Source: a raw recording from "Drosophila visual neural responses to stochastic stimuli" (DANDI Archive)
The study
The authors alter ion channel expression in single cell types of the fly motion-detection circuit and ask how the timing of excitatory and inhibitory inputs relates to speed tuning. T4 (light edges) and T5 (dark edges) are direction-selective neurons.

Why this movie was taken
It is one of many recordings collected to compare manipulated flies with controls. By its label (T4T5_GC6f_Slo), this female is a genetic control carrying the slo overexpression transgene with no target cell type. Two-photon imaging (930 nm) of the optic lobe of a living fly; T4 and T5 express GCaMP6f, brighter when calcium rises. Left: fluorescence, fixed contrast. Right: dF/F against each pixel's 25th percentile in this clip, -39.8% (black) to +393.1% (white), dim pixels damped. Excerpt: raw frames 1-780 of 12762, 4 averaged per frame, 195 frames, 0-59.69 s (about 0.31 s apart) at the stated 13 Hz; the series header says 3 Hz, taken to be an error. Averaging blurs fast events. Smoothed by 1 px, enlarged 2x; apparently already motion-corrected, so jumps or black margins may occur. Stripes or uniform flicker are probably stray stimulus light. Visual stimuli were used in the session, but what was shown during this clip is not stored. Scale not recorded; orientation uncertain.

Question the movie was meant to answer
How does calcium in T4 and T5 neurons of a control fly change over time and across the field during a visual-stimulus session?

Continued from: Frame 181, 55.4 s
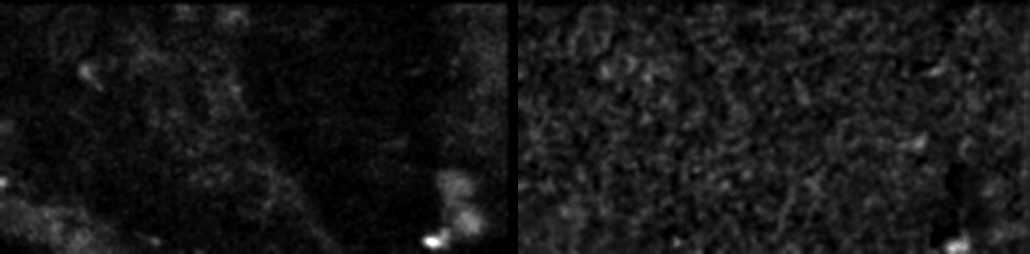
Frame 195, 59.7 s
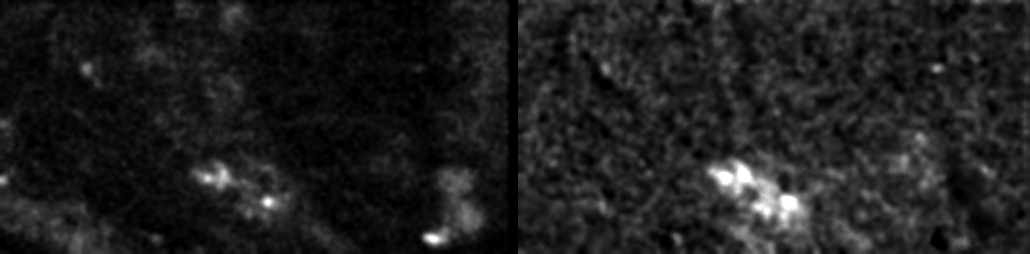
The T4/T5 array starts a fifth strong response just as the clip ends. The main neuropil is at rest at 59.1 s; at 59.4 s a compact group of varicosities in its lower part switches on, and by 59.7 s intense activity has spread to varicosities and linking processes farther from the bright bodies, in raw fluorescence and dF/F. The bright bodies barely move between those frames, so depolarization opening calcium channels explains this better than displacement.

This step runs away from the bright bodies and along the deeper strip that carried the first two sweeps, not the border strip of the third and fourth. Across the dim region, a weak patch beside the bright bodies at 59.1 s gives way to one farther from them at 59.7 s, in the same direction. Two frames make the direction likely rather than certain.

Earlier, the weak signal beside the bright bodies is followed by a punctum and small tuft farther along the dim region at 55.7–56.6 s. The brain shifts at 56.0 s, yet the tuft is still there at 56.3–56.6 s, when the neuropil has moved back, so a weak response of the dim region alone is plausible.

The strong onset, nearly 14 s after the fourth, falls slightly later than the predicted 56–58 s. Five responses about 10–14 s apart still favour repeated visual drive of local groups over random firing, though the interval is not fixed and the stimulus remains unknown.

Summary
T4 and T5 cells compare excitatory and inhibitory inputs from neighbouring points in space. An edge moving in a cell's preferred direction depolarizes it and opens calcium channels, which GCaMP6f reports. Because the arrays are retinotopic, a moving edge should drive neighbouring cells in turn.

Apart from weak local rises in two patches at 8.3–10.2 s, the array rested until 11.4 s. Groups of processes then lit up in sequence until about 13.2 s. Similar responses began at 23.1, 33.5, 45.8 and 59.4 s; the complete ones lasted about two seconds. The first two travelled away from the bright bodies along a strip deep in the main neuropil. The third and fourth travelled toward them along a parallel strip next to the dim region. The fifth, cut off by the clip's end, began on the deep strip, apparently moving away. Individual sites stayed above half of their peak for about 0.6 s. Processes in the dim region joined each sweep and sometimes responded alone. The bright bodies mostly showed displacement.

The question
Calcium is low for most of the minute and rises in brief bouts about 10–14 s apart. Within a bout, activity passes between neighbouring groups instead of filling the field: 11.4–13.2 s and 23.1–24.6 s show travel one way, 33.5–35.4 s and 45.8–47.7 s the other. Weaker local signals fall between bouts, as at 28.9–30.5 s, while 36.3–45.5 s shows near-complete quiet.

Moving edges remain an inference, but the timing is probably set by the stimulus. In four of five other flies from the same study (three other controls and one with a manipulation), bouts tend to fall at similar clip times, near 11–13, 23–24 and 34–35 s. In one of those controls the sweeps also run in the same order of directions. The fifth fly did not align. Stimulus identity, speed tuning and voltage timing cannot be read, and one control fly says nothing about slo.

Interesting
1. Direction selects the strip. Along the upper part of the main neuropil, the deep strip rises by more than 100% dF/F in the first two sweeps but under 20% in the next two; the border strip rises by about 70–80% only in the latter. In other flies each lobula plate layer has one preferred direction, and layers 1 and 2, or 3 and 4, are opposed (PMC5582866). Two neighbouring layers would explain this. I am confident of the separation, less so of the layer identity. Edges of known direction with a layer marker would test it.

2. The dim region is not segregated this way: several of its sites respond in opposite sweeps, and at 28.9–30.5 s it responded alone while the main neuropil stayed at rest. It could be a dendritic layer, since dendrites of all four T4 subtypes share one medulla layer and those of T5 one lobula layer (PMC7240302). This is a guess; tracing these processes in a volume, with T4-only and T5-only flies, would test it.

3. A deep neurite brightened at 48.3–48.9 s, after the fourth sweep, and took about three seconds to fade. It was also bright from 24.3 to 26.8 s, late in and after the second. Sideways movement does not explain either episode, but a focus change could. Late or spontaneous calcium in one fibre is possible. Volumetric imaging with a calcium-insensitive red marker would separate these.

